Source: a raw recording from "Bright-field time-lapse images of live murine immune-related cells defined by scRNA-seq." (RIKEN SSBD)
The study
The depositors filmed single live mouse cells, then isolated each with an automated cell picker and profiled it by single-cell RNA sequencing, which gave its type. One set covers three cell lines (T cell, leukemia, hematopoietic progenitor), apparently imaged as a mixture (inferred from the file name); another covers primary blood CD4+ T, CD8+ T and B cells.

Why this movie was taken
It is one of many single-cell recordings in a collection pairing live appearance with a sequencing-defined type; it was not chosen for any event. This cell was assigned to the leukemia line. No treatment, stimulus or control is recorded; medium, temperature and substrate are unknown. Greyscale bright field, one focal plane, Nikon Ti2-E, 20x objective; there is no fluorescent marker, and brightness is optical contrast that depends on focus. 30 frames, 1 min apart, 0 to 29 min. The field is a 32 x 32 µm crop, enlarged 4x to 0.08 µm per pixel, so fine detail is interpolated; contrast is fixed and no frames were dropped or averaged. The crop appears re-centred on the cell in each frame (inferred), so travel across the dish cannot be read. Any other cell in view is of unknown type.

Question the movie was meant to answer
What do the shape, outline and visible internal texture of this cell look like over 29 min, and do they change?

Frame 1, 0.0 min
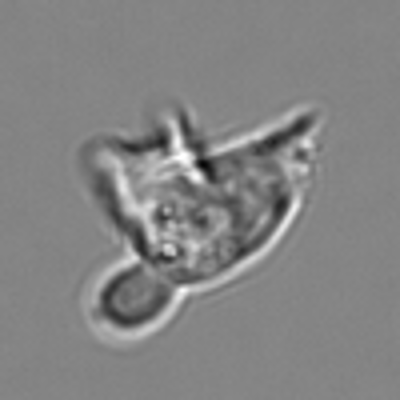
This is one living mouse leukemia-line cell, whose outline depends on a contractile actin-myosin cortex beneath the plasma membrane. In leukocytes generally, actin polymerisation pushes out thin sheets and ruffles, while cortical contraction raises internal pressure, drives blebs where membrane detaches from the cortex, and shapes the uropod, the knob at the rear of a migrating cell (PMC2808253). The recording applies no known stimulus; it asks how the shape and internal texture of this sequencing-typed cell behave over half an hour.

The cell starts far from round. Its body, roughly 15 µm across, draws out into sharp ridges and pointed folds on one side, probably actin-supported ruffles or lamellae, some standing out of the focal plane. At the opposite corner it bears a smooth dome about 6 µm wide, with an interior nearly free of granules and a faint line across its neck. Folds at one pole and a smooth knob at the other suggest a polarised, crawling cell, with the dome as uropod; a large bleb would look alike, and a small attached cell or fragment is possible. The cell body holds refractile granules, probably vesicles or lipid droplets, clustered near the dome's base; the nucleus cannot be outlined with confidence. Early apoptotic blebbing could also produce such a dome, so whether it trails a moving cell will be informative.

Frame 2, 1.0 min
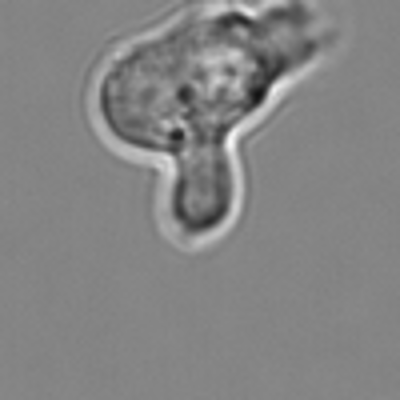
The cell is crawling: relative to the faint fixed background, it moves about 9 µm within a minute, away from the dome. The dome therefore trails, as a uropod would, and the folded side is the front. Front and rear both advance 8-9 µm, so protrusion and rear retraction keep pace, which strongly favours a living, motile cell over early apoptosis.

The advancing cell has also rebuilt its outline. Where sharp folds stood, it now bulges into a broad, smooth lobe, so the same pair of granules that lay about 2-4 µm from that edge now lies about 5-6 µm inside it. Cytoplasm probably flowed into this side as the cortex there relaxed and contracted elsewhere. The granules have turned from bright to dark, so a change of focus or height may account for part of the ridges' loss.

The dome is now a blunt finger, about 4.5 µm wide and 6-7 µm long. Its interior runs into the body without the earlier line across the neck, which weakens the attached-cell idea. Blurred folds persist at the front, which the crop partly cuts off.

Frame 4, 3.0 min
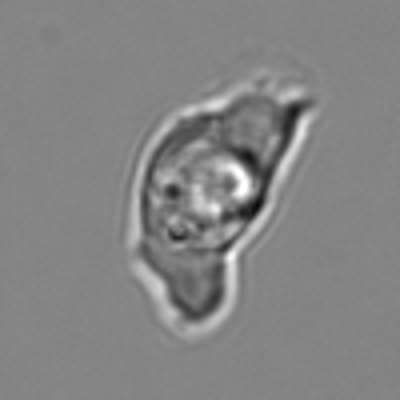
The cell keeps crawling at about 7-8 µm/min with the finger trailing, and raises and takes back a bleb beside it within about two minutes, as expected if local membrane detachment near the contractile rear is followed by rebuilding of the cortex. By 2 min the broad lobe has slimmed, and a round bleb about 4 µm across stands on a narrow neck at the cell's rear margin, while the finger has shortened. By 3 min the round bleb is gone, leaving only a slight corner, and the finger has become a broad-based cone. The place on the dish where the bleb stood is in view and empty, so it probably retracted or merged into that base; a fragment that broke off and floated away is less likely.

The cell is now about 19 µm long. Clear, granule-poor cytoplasm fills the rear cone and a smooth bulge at the front, beside a sharp ridge, while granules crowd the middle. Cortical squeezing probably drives fluid cytosol outward past the bulkier nucleus and organelles, although the bright central crescent partly depends on focus. A bleb that comes and goes during steady travel fits a contractile, motile cell better than an apoptotic one.

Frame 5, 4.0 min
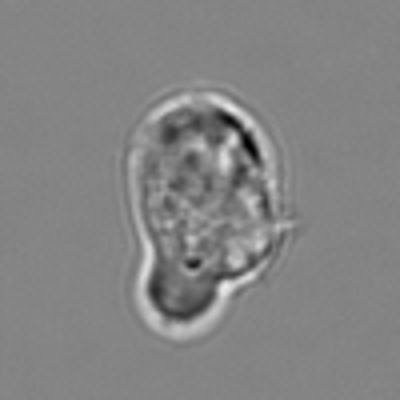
The cell advances about 10 µm within this minute, and its body fills the pointed front as it goes, probably because cytoplasm flows forward while the rear contracts. The sharp ridge and the clear bulge beside it are gone, replaced by a smooth, rounded front with mottled, granular cytoplasm close to the edge. The front margin moves forward about 9 µm and the rear about 10 µm, so the drop in length from about 19-20 to 17 µm reflects a rear that catches up, not a tip that is pulled in. A thin spike, nearly 2 µm long, now stands on one flank; it could be a retraction fibre, a filopodium or the ridge's remnant.

The trailing cone has rounded into a granule-poor dome about 5 µm wide, as tension in a uropod's cortex would shape it. One dark granule, probably the one previously nearest the cone, has reached the dome's base. The central bright crescent has broken into finer mottling, so it was not a lasting structure; cell rolling or focus probably contributes. Such fast, directed travel argues against early apoptosis.

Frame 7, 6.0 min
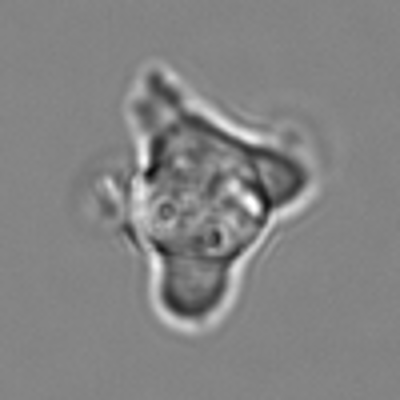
The cell keeps crawling at about 8-10 µm/min, first as a rounder body and then with new protrusions at its front and flanks, probably as actin assembles folds on a cell whose cortex stays contractile. At 5 min small ridges crown the front. By 6 min an irregular fold extends about 4-5 µm there, and a smooth, granule-poor wedge about 4 µm long stands on the adjacent flank. A blurred structure on the other flank may be another fold, out of focus. The cell covers ground even with a nearly smooth outline at 4-5 min, so large visible folds are not needed for its speed.

The dome persists at the rear, about 5 µm wide, and so outlasts the bleb that came and went around 2 min, as a uropod would. A thin arc now crosses its neck and another the wedge's base, both continuing the rounded body's contour. They could be cortex, or the edge of a large nucleus or organelle-rich core, which in crawling leukocytes commonly sits just ahead of the uropod. The likely same granule now lies on the body side of the dome's arc.

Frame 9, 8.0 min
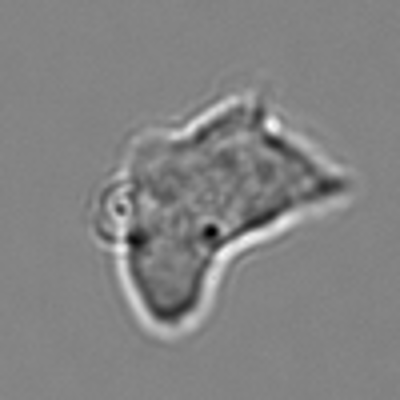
The cell swaps one set of protrusions for another while its travel slows from about 8 to 6 µm/min, probably as actin folds assemble and collapse in under a minute and cortical tension redistributes. At 7 min a crumpled fold, roughly 5-6 µm across, replaces the smooth wedge on that flank, and ridges converge at the neighbouring front corner. By 8 min the crumpling is gone and this side is drawn into a sharp point, as if the fold had collapsed into a tapered protrusion, although rolling could also turn a sheet edge-on.

The trailing dome shortens and narrows at 7 min, its neck arc still present, then becomes a blunt lobe open to the body. The arc's disappearance fits an organelle-rich core that shifted or left focus, or cortex being dismantled so that cytoplasm can mix. On the opposite flank, a thin flap at 7 min gives way to a round, thin-rimmed bulge projecting about 2 µm, perhaps a new bleb or an overlying fold. Remodelling continues during directed crawling; no condensation or fragmentation is evident.

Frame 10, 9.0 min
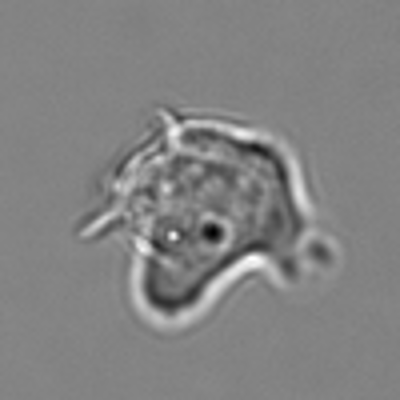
The cell veers toward its pointed side, and its body catches up with the point within a minute, probably as pressurised cytoplasm flows in where the cortex yields. The body moves about 5 µm that way, whereas the tip stays within about 4 µm of its earlier place on the dish. The sharp tip thus becomes a broad, smooth lobe with a short, hooked tail left at its edge, perhaps held by an adhesion. A blurred round body nearly 3 µm across sits beside the tail; it could be a small bleb, a curled fold or a fragment pinching off.

Beneath the lobe's margin, a granule-poor strip about 2 µm wide is bounded inside by a thin line that meets a spike at the cell's edge. This resembles membrane lifted off old cortex, but a fold or the edge of the organelle-rich core would look similar. On the other flank, the round bulge has given way to a thin, straight projection about 3-4 µm long, probably an actin-supported fold seen edge-on. The trailing dome has shortened but persists, with a line across part of its neck.

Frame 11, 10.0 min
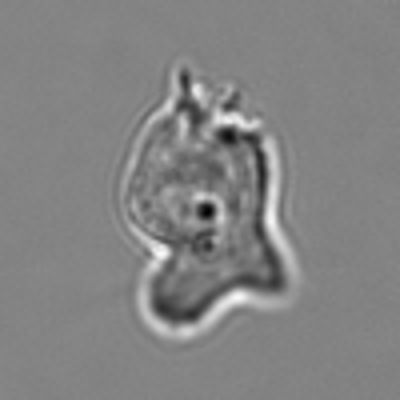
The cell advances about 4 µm and pulls out longer, because its front moves nearly 6 µm while its rear moves only about 3 µm. One rear corner hardly moves at all: the hooked tail fills into a broad, blunt corner whose tip stays within about 2 µm of the same place on the dish, as a local adhesion would hold it. The round body beside the tail is no longer separate, and the corner now reaches to within about 1 µm of where it sat, so it probably rejoined the cell.

Folding has shifted to the front, where a spike and crumpled ridges project 2-4 µm, probably actin-supported. The straight projection is gone and that flank is smooth, its contour continuing inward as a short thin line at the dome's neck. Granule-poor cytoplasm runs along the other flank into the dome, which persists at about 5 µm wide, so this line is not a complete barrier. A faint, out-of-focus streak now runs back from beside the dome, possibly a retraction fibre.

If the two prominent granules are the same pair, their axis has turned by nearly 90° while the dome kept its position, suggesting internal flow or core rotation. The smaller one's switch from bright to dark suggests it also changed depth.

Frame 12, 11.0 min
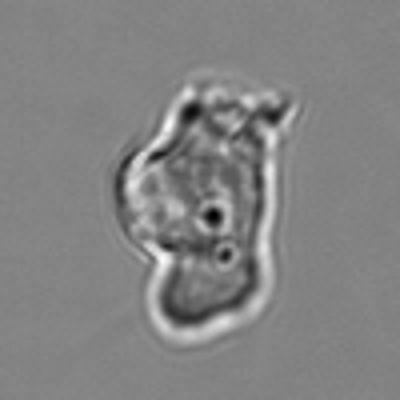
The cell moves on by about 5-6 µm and releases its lagging rear corner, which now travels forward and merges with the dome into one broad, granule-poor lobe about 7-8 µm wide. Loss of an adhesion there, with cytosol redistributed as tension changed, would explain this. A darker line runs from the notch on one flank across more than half of the lobe's base, ending near the smaller granule. It could be cortex, a fold or the edge of the organelle-rich core; granule-poor cytoplasm still passes beside it. The faint streak still slants back from the rear into the dish, supporting a retraction fibre.

Relative to its larger neighbour and the lobe, the smaller granule has moved nearly 2 µm rearward and sharpened, suggesting local flow or a tilt in the core rather than bulk transport.

On the notched flank, a thin-rimmed bulge projects about 1 µm beyond a bright line that continues the body's contour. This may be membrane lifting off cortex, or a fold at another height. Crumpled ridges persist at the front, now between two corners, so folding leads and the rounded lobe trails.

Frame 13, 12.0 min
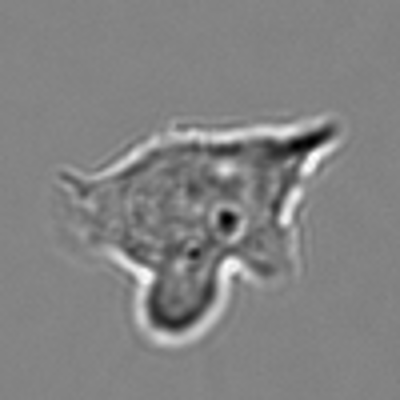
The cell fans out across its direction of travel while still advancing about 6-7 µm, probably by assembling thin actin-supported sheets on both flanks of its front. It widens from about 13-14 to 21-22 µm and shortens by about 2 µm, because the rear moves up faster than the front. The crumpled ridges become a nearly straight leading edge, as if the folds were pulled taut between the corners. The flank that carried the thin-rimmed bulge extends into a tapered, faint-edged flap about 5 µm long. This leans toward a fold or sheet rather than a bleb, although a bleb could have collapsed into it. The opposite flank bears a second pale flap beneath a sharp, dense corner.

The broad rear lobe has narrowed to a rounded dome about 5 µm wide, so its merger at 11 min was temporary, and faint straight streaks now trail from it like retraction fibres. The line across its base is largely gone. The smaller granule has shifted 2-3 µm sideways with the dome and lies at its open neck, while the larger moved about 1 µm the other way, consistent with local flow or tilt.

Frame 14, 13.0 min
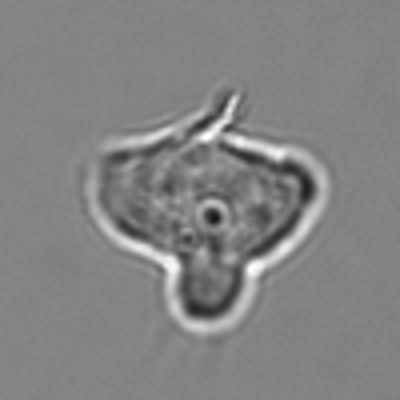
The cell advances about 5 µm and rounds off its fan, probably as one flank sheet collapses and cytoplasm fills the space behind the other. On one side the flap's margin withdraws by about 4 µm; on the other, a smooth shoulder fills out to where the sharp corner stood. Both shoulders are now rounded, with mottled cytoplasm reaching close to the membrane, and total width falls from about 22 to 18-19 µm. The corners were therefore not lasting attachments.

The taut leading edge has buckled into a slanting spike about 3-4 µm long. Its base continues as a faint line into the body, suggesting a membrane fold seen edge-on, perhaps gathering surface released by the flaps, rather than a filopodium.

The dome persists at the rear, slightly narrower and centred between the shoulders, with at least two faint, straight streaks trailing behind it, probably out-of-focus retraction fibres. A constricted neck between evenly contracting flanks could produce its shape. The smaller granule now sits on the body side of the neck and about 1 µm nearer its larger neighbour, so it did not enter the dome.

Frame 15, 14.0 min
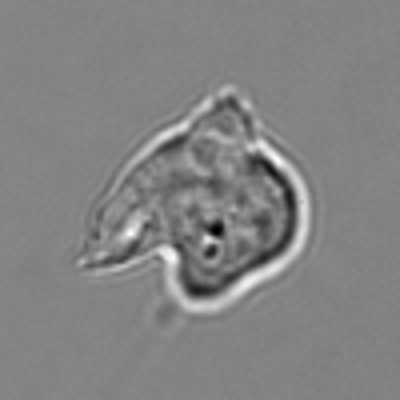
The cell slows to about 2 µm/min and loses its symmetry, probably as cytoplasm shifts away from one shoulder and the cortex yields beside the dome. That shoulder thins into a pointed flap reaching about 6 µm from the remaining notch, with a bright crease that suggests a folded, actin-supported sheet. The opposite shoulder rounds smoothly into the dome, erasing the neck on that side. The dome is now a short lobe open to the body, and a small out-of-focus knob with a faint straight streak trails from it, consistent with a retraction fibre still attached behind the cell. Shape change is as vigorous as before, so the slowing reflects less net displacement rather than less remodelling.

The smaller granule has moved about 2 µm, to the level of the remaining notch and closer to the lobe tip. Its larger neighbour moved only about 1 µm, as local flow through a widening neck or core rotation could produce.

At the front, a pale, granule-poor peak about 4 µm high replaces the spike. This supports a membrane fold opening face-on, although cell rolling or a new sheet could look alike.

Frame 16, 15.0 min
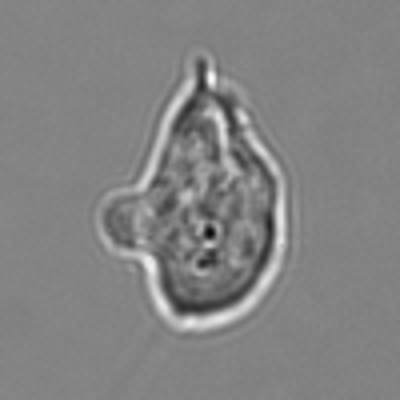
The cell lengthens by pushing out its front: the front end advances about 6 µm while the rear follows by only 2-3 µm, probably because cortical tension narrows the flanks and drives cytoplasm forward. The body is now about 11 µm wide and 19 µm long, plus a 2-3 µm spike at the front. The pointed flank flap is drawn in. Where it stood, a smooth, rounded protrusion about 5 µm wide projects 3-4 µm. It may be a new bleb formed after the flap collapsed, or the flap itself refilled with cytosol. Mottling and a faint arc mark its base, but no continuous line closes it off.

The dome has lost its notch and widened into a blunt, granule-poor rear, still trailing a faint straight streak. At the front the pale peak has narrowed to the spike, with a bright crease about 5 µm long running into the body, consistent with a sheet folding up again.

Both granules moved by only about 1 µm or less within the cell, which argues against major rolling. The smaller now looks two-lobed, perhaps two overlapping vesicles or a focus change.

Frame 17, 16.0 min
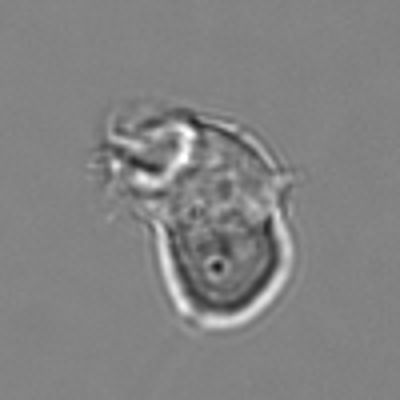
The cell almost stops, moving only about 1.5 µm, as its front collapses: the leading end pulls back nearly 3 µm while the rear stays almost in place. The spike and the rounded side protrusion are both gone. Near where they stood, the membrane is crumpled into a curled structure about 6-7 µm across, with a bright crescent along its inner edge. The spike's sheet may have bent over, or the protrusion may have deflated, leaving slack membrane; a cup-shaped actin ruffle would look similar. Fine whiskers beside it could be filopodia or retraction fibres.

The rear is now a smooth, granule-poor lobe about 10 µm wide, set off by notches on both flanks but with no continuous line across its base. Cytosol displaced from the failing front probably swells it, while mottled cytoplasm and bulkier organelles stay ahead of it. Losing the front while the rear loses its narrow shape suggests that polarity is weakening.

Only one sharp granule remains there. Either the larger moved nearly 3 µm into the lobe, or the smaller stayed almost still while its neighbour left focus.

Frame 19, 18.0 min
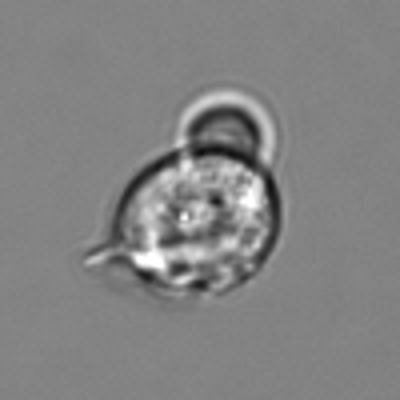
The cell reverses. At 17 min it has backed up by about 2-3 µm, its broad rear lobe squeezed from about 10 to 6-7 µm and its front reduced to a straight crease with fine whiskers; one granule sits at the dome's neck and a second about 5 µm away in the body. By 18 min the body lies about 20 µm away on the former rear side, nearly round at 12-13 µm across, with a thin tail nearly 3 µm long.

The dome now stands on the side of the former front. The likeliest reading is that polarity switched: the old rear yielded, the body rushed that way and a new rear knob formed behind it. The 17-min place of the old dome is in view and empty. Yet 20 µm in a minute is about twice the cell's fastest earlier step, so a switch of the crop to a similar neighbouring cell cannot be excluded.

A dark contour crosses the new dome's neck, perhaps cortex or just the body's overlapping edge. The body's reversed contrast suggests that it thickened or changed height, so its bright mottling cannot be read as condensation.

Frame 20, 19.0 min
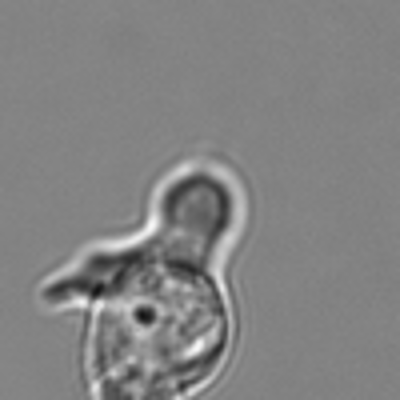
The cell crawls about 10 µm away from the dome, which trails and is drawn out. The low dome, about 3 µm tall, becomes a finger about 7 µm long and 5 µm wide, not by extending outward but because the body moves off slightly faster than it; the finger itself is carried forward about 9 µm. This is how a uropod behaves, so the cell has a new rear on the side of its former front. The thin tail apparently gives way to a thicker wedge reaching 4-5 µm past the flank, either the same projection refilled or a new fold opening.

A dark arc still continues the round body's contour across the finger's base, but the finger's lower part holds finely mottled material beyond it. So the arc may be cortex that lets small organelles through, or the edge of a bulky core, perhaps including the nucleus, lying at another height.

A single dark granule is sharp again and the cell's edge contrast has flipped back, supporting focus or height change, not condensation, at 18 min. The crop cuts off the front end, so total length and events there cannot be judged.

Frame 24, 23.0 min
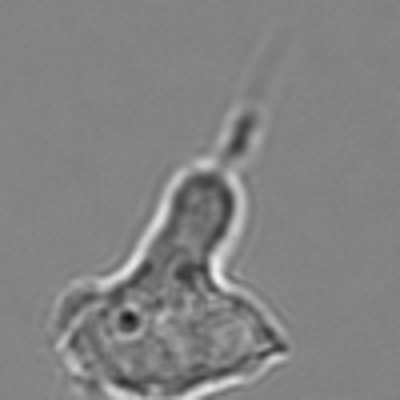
The cell crawls back within about 4 µm of the path travelled outward, at 9 µm/min from 19 to 20 min and 7 µm/min to 21 min, then stalls and spreads. The wedge is gone by 20 min and the body rounds. Folds crumple the front at 21 min, and by 23 min it fans into pointed corners about 18 µm apart, with a thin flap at one shoulder, while the cell slips back by 1-2 µm. It may be exploring for a new direction, or a rear attachment may be resisting it.

The rear finger persists at about 5 µm wide, and a straight thread lengthens from its tip, faint at 20 min and roughly 12 µm long by 23 min. The thread appears as the finger leaves a place the cell occupied at 19 min and points back toward it, so it is probably a retraction fibre or membrane tether still stuck to the dish; migrating cells commonly leave such fibres (PMC9786993). The dark segment near the tip may be cytoplasm in the thread, or the part in focus.

The neck arc has faded and a second granule sits in the open neck, so the finger is not sealed off. Such organised polarity makes apoptosis unlikely.

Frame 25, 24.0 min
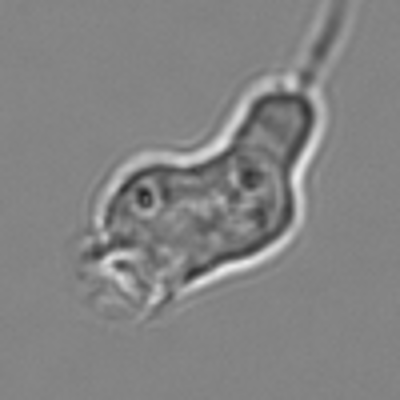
The cell starts to turn, shifting its centre about 4 µm to the side while the rear finger follows by only about 2 µm, and its front collapses from a broad fan into a crumpled ruffle. Actin sheets probably fold up as cortical tension smooths the flanks. The pointed corners, about 18 µm apart at 23 min, are gone. Instead, bright, blurred folds about 6-7 µm across crowd the end away from the finger, and the body between is compact and about 10 µm wide.

The finger stays about 5 µm wide and keeps its thread, which now shows a longer dark stretch before the crop cuts it off. Persistence of both behind a moving body supports a uropod with a trailing tether.

A thin arc again crosses the finger's base and continues just inside one flank, enclosing the second granule. It may outline a bulky organelle-rich core, perhaps including the nucleus, rather than a seal. The two granules have separated from about 6 to 8-9 µm, as internal flow or core tilt could produce.

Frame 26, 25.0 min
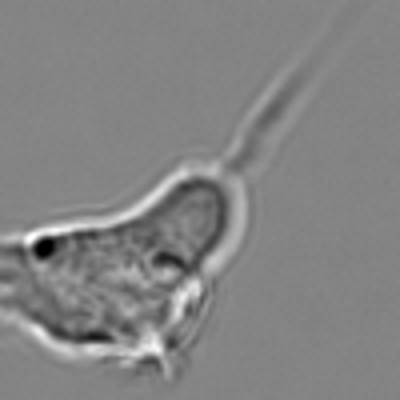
The cell sets off on a new heading, moving about 7 µm in the minute, led by a pale, smooth-sided process 5-6 µm wide. This process points along the direction of travel and leaves the crop, so it is probably a new leading protrusion. The crumpled ruffle at the old front is gone, and bright folds with a spike now occupy the flank beside the finger's base, either a re-formed ruffle or the old one carried round as the cell turned.

The finger follows at the rear, its thread straight for about 17-18 µm and swung by about 10°. The thread's lines at 24 and 25 min both lead back to a spot the cell covered at 19 min, as a tether pivoting about a fixed anchor would, whereas a filopodium or a free filament need not.

The finger's neck arc is gone. A dark curved structure near its base may be the second granule or a fold. One granule, much darker, lies against the membrane where the leading process begins, about 10 µm from the other; changed focus probably accounts for the darkening.

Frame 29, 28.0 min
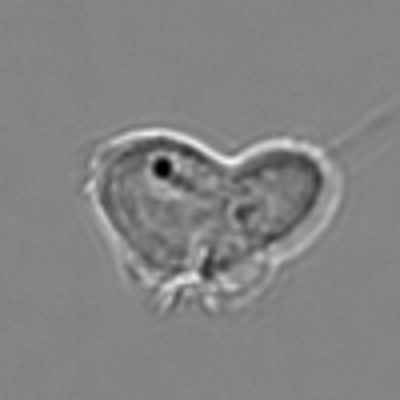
The cell crawls on at about 5-8 µm/min behind a broad, ruffled front, dragging a tether that is fixed to the dish. By 26 min its body has advanced over the place of the pale process, which therefore widened into the front or was overtaken; no neighbour is in view there. The front has a thin, frilled margin until 27 min, while the folded flank opens into a smooth, pointed lobe, as a sheet unfolding or filling with cytosol would. By 28 min the cell has rounded into two lobes and folding returns on this flank, beside a thin-rimmed bulge.

The finger shortens, then apparently merges with the flank lobe into a rear end about 8 µm wide. Its thread swings by about 15-20° between 25 and 28 min, yet its line keeps passing within about 2 µm of one spot on the dish, where the cell lay at 19 min, as the finger moves from about 20 to 35-40 µm away. That identifies an anchored retraction fibre or tether rather than a filopodium. The local kink near its base at 26 min may be brief slackening.

The curved structure was probably the second granule; the pair now lies about 7 µm apart, down from 10, as the cell gathers inward. No condensation or fragmentation is evident.

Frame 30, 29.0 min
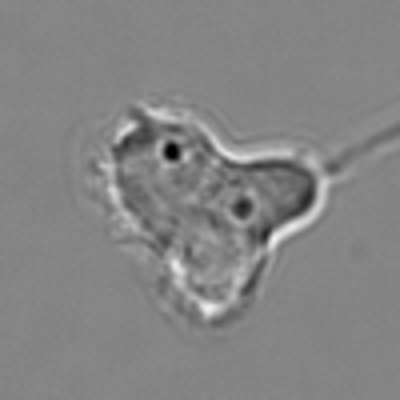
The cell advances about 5 µm more and separates its merged rear again, probably as cortical tension pinches in between two lobes and cytoplasm refills the folded flank. The thread-bearing side narrows to a smooth, granule-poor finger about 5 µm wide, while the crumpled folds and thin-rimmed bulge give way to a mottled, rounded lobe about 7 µm wide. Fine frills and short spikes, probably actin-supported, roughen the leading side, with a bright fold at one corner.

The thread still leaves the finger's tip, straight and in nearly the same direction; its darkening probably reflects focus. It still points to within about 1-2 µm of the same anchor on the dish, now almost 40 µm from the finger, so the tether has lasted about ten minutes. The finger's return at its root shows a lasting rear pole whose shape is transient.

The granules stay about 7 µm apart and their axis turns only about 10°, arguing against major rolling. The recording ends with the cell still crawling and remodelling, without visible condensation or fragmentation, as a living, motile cell would, although later death is not excluded.

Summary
This leukemia-line cell crawls like an amoeboid leukocyte, with changing folds and sheets in front and a smooth, granule-poor dome or finger, about 5 µm wide, trailing as a uropod. Probably, actin assembly builds the front and actomyosin tension draws in the rear; neither molecule is labelled. Measured against the faint fixed background, it travels about 95 µm in 15 min, at 4-10 µm/min until 13 min. It replaces most folds between successive minutes, raises and loses a bleb beside the rear at 2-3 min, and fans its front to about 22 µm at 12 min. It slows to 1.5-4 µm/min at 13-17 min as the front collapses, then apparently reverses: by 18 min it lies about 20 µm back, with a dome on the former front side. It returns near its outward path, pauses at 22-24 min, and crawls about 30 µm in a new direction by 29 min. Faint streaks trail from the rear at 10-17 min, and a clear thread from 20 min to the end.

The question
The cell is irregular and changes throughout. Its outline combines sharp folds, smooth lobes and, late on, a long thread (0, 8, 13, 19 and 29 min), while the polarity of folded front and smooth rear persists apart from the reversal. Its interior is finely mottled, with one or two prominent granules and clearer cytoplasm in the dome. The granules change position and contrast, but the texture shows no sustained trend. The movie answers clearly for shape and outline, and only partly for texture: focus, height and interpolation alter contrast (notably at 18 min), and the nucleus is never identified. The crop cuts off the front at 19-23 and 25 min. Sustained crawling without condensation or fragmentation shows a living cell. One cell cannot define a leukemia-line phenotype.

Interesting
1. The thread is anchored: from 20 to 29 min its line passes within about 2 µm of one spot that the cell covered at 19 min, while the finger moves almost 40 µm away. I am confident of the anchor, less of whether it is an actin-filled retraction fibre or a bare membrane tether. Membrane and F-actin labels, and cutting it to see recoil, would tell.

2. The reversal at 17-18 min swaps front and rear within a minute, after the front collapsed. The 20 µm step is unusually large, so a crop switch to a similar cell is possible; the return near the same path and two similar granules favour one cell. Uncropped images with myosin and F-actin reporters would test this.

3. A line repeatedly crosses the dome's neck (0, 6 and 19 min) and disappears. It could be cortex, or the edge of a bulky core, perhaps including the nucleus. Granules at the open neck argue against a lasting seal; 3D imaging of F-actin, membrane and DNA would separate these.

